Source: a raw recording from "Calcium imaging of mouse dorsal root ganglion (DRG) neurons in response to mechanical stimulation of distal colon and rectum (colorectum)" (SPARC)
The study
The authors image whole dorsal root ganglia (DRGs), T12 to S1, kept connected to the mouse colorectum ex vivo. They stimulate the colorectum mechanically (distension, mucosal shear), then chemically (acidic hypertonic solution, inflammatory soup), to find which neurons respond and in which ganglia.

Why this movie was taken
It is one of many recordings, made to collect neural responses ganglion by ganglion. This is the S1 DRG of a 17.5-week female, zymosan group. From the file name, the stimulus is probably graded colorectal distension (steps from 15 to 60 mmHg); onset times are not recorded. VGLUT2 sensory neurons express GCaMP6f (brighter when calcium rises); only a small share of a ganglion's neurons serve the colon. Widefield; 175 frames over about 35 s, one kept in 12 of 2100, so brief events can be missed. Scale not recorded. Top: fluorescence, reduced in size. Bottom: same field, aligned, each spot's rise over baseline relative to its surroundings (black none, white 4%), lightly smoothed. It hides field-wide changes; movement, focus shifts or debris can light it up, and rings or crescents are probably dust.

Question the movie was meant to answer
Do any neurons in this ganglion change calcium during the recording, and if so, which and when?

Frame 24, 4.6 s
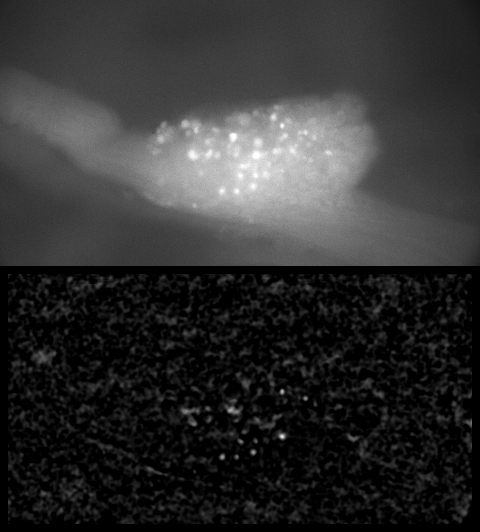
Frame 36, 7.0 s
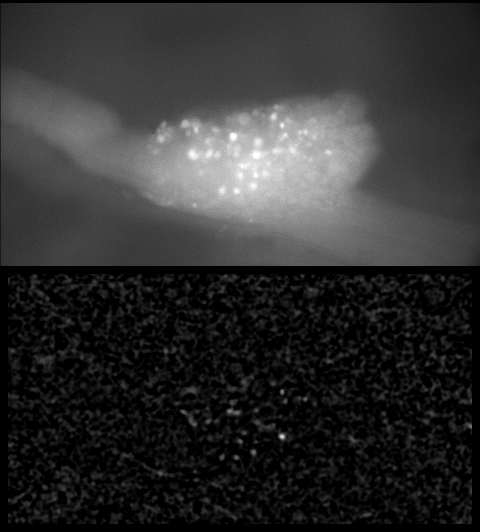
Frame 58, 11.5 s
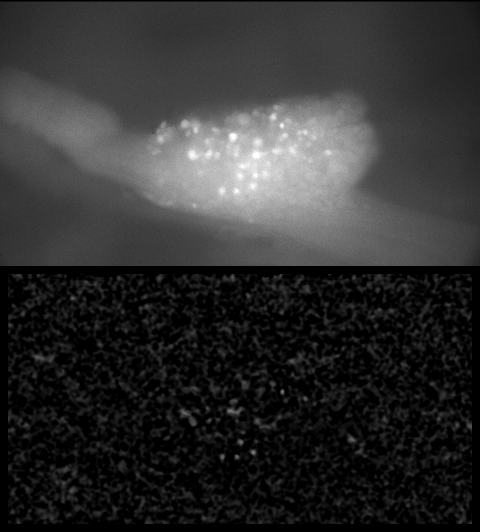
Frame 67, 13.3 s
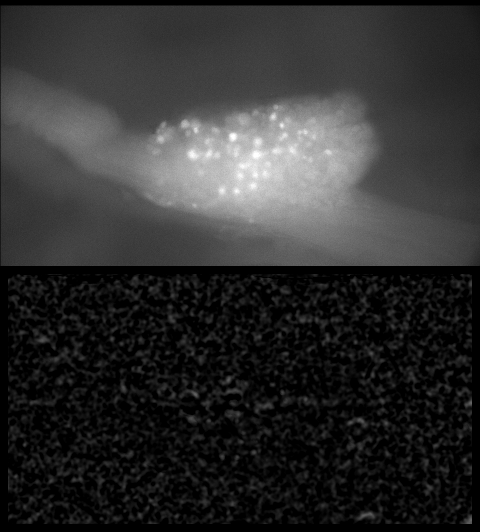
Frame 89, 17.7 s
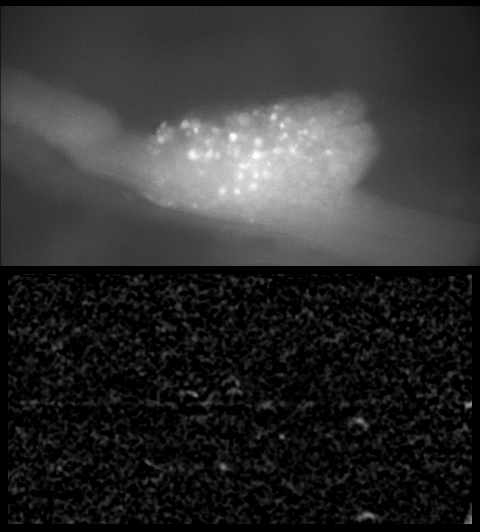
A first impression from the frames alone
A neuron fires most strongly before any probable distension step and falls silent in the two largest. Seen: one soma-sized spot rises from about 4.2 s, is strongest at 6.2 to 6.6 s, fires again at 9.3 to 10.5 s and 17.1 to 18.9 s, then stays at background through the third and fourth displacements. Neighbouring somata hold steady during its swings. The first ganglion displacement comes only at 6.8 to 7.0 s. Known: graded stretch-sensitive colonic afferents fire more as pressure rises. Inference: this is ongoing activity, or drive from another tissue or from colon contraction, rather than pressure coding. If ongoing firing is common in zymosan-group ganglia, it would contaminate counts of stretch responders that lack a pre-stimulus baseline.

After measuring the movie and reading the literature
One sensory neuron fires unrelated to gut stretch
In one mouse ganglion, one nerve cell out of 92 flickered with calcium before the gut was visibly stretched and showed no timing link to the stretches, which most likely means background firing rather than pressure sensing.

The tests that would settle this (a pressure log, a rest recording, nerve block, the full 2100 frames) cannot be run here. What can be said is narrower than the first claim.

One soma of 92 in this S1 ganglion brightens in short bursts before visible movement. It steps up at frame 22, peaks at frame 33, and flashes again at frames 48, 87 and 90. The patch is compact, returns to the same pixels and reaches about 6% of raw fluorescence, a size and decay like the action-potential transients this laboratory reported. Neighbours instead change together with focus and displacement. Processing is an unlikely source, since the signal is in the deposited fluorescence. Keeping one frame in 12 can hide events or merge them, so spike counts and exact onsets are uncertain.

Several measurements go against the first reading. The whole ganglion shifts slightly at frame 31, one frame before the strongest burst. Only 3 of 7 onsets precede all movement, so 'strongest before any step' is unsafe. The silence in the two largest steps is also weaker than claimed. Copies of the cell's own large burst would have been found there (16/16 and 15/16), but its smaller events would have been missed in step 4 (0/16 each) and sometimes in step 3 (10/16 and 13/16). The cell is equally silent in the rests, and such clustering arises by chance with p 0.16 to 0.03. Suppression by pressure is not supported.

Onsets are not detectably tied to displacement: 3 of 7 fall in steps, 3.9 expected, and 1 of 4 steps has an onset within a second of movement. Seven onsets give little power. The cell fires in 0 of 3 other recordings of the ganglion, where large bursts would have been found every time. So any ongoing firing is intermittent. A different S1 neuron fires once before shear movement (1 of 92), and a saline L6 cell has a brief early rise. Sporadic activity may therefore not need zymosan, but one saline movie cannot test this.

The best reading is low-rate ongoing firing in a neuron of unknown target (about 65%). A small onset-evoked part, or colon contraction, remains possible: the 2021 bath recipe lists no nifedipine, unlike 2019. The parts of the source paper read report evoked responses only, normalised to pre-stimulus intensity, so the worry about missing baselines is weaker than stated. The nearest paper opened, PMC11017743, already shows spontaneous transients in DRG somata with lidocaine control. What remains is one unverified example in an attached S1 ganglion, useful mainly as a caution.

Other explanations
1. Ongoing firing plus a small onset-evoked part: the burst at frames 32-33 follows the shift at frame 31, perhaps valve opening. Against: 1 of 4 steps has such an onset; none in Lyr2. About 15%.
2. Colorectal afferent driven by spontaneous contraction or mucosal contact. For: the 2021 Krebs recipe lists no nifedipine, the 2019 one does. Against: no ganglion movement in frames 1-30. Untestable without pressure. About 13%.
3. Low-threshold afferent that adapts. Against: starts before movement; 0 of 2 larger steps show a burst. About 4%.
4. Artefact of focus, motion, debris or processing. For: neighbours lose 5-45% contrast with focus in steps 3-4. Against: position and sharpness are stable in frames 22-30, 91 of 92 spots do not pass the same test, and the signal is in the deposited fluorescence, not only the processed panel. About 3%.

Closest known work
Nearest: PMC11017743 (opened, passages): spontaneous calcium transients in L4 DRG somata of inflamed mice in vivo, verified by lidocaine. Same: ongoing transients in single DRG somata. Differs: somatic ganglion, GCaMP6s, in vivo, nerve-block control. Left as new: only one unverified example in an S1 ganglion kept attached to the colorectum.
PMC7991386 (opened, parts): same preparation and protocol; evoked responses only in the parts read.
PMC6513768 (opened, passages): same laboratory, L5-S1; single action potentials give over 3% with return in 1-2 s, which fits this cell.
PMC5117853 (opened, passages): inflammatory soup on skin afferents; nothing directly comparable found.
PMC3791392 (opened, passages): ongoing discharge in colon afferent endings under maintained stretch; differs by being stretch-driven.
PMC6288476 (opened, passages): review; mucosal afferents generally silent at rest.

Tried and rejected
Simultaneity of Lyr1 and Lyr2 from background fluctuation: correlation 0.90 at a 1-frame lag, dominated by step-locked artefact, so uninformative. Separate trials are inferred from unequal lags (about 1 frame for distension, about 3 for shear) and from a shear transient present only in Lyr1; if wrong, Lyr2 is not an independent repeat. Bleaching and drift rejected: regional mean falls smoothly by about 2.5%. Zymosan versus saline prevalence: one saline movie, not testable. A looser pre-step detector gave hits near threshold (z 7-8) in most movies; the stricter one left 1, 0, 1 and 0 of 92. A weak zymosan L6 signal was not counted.

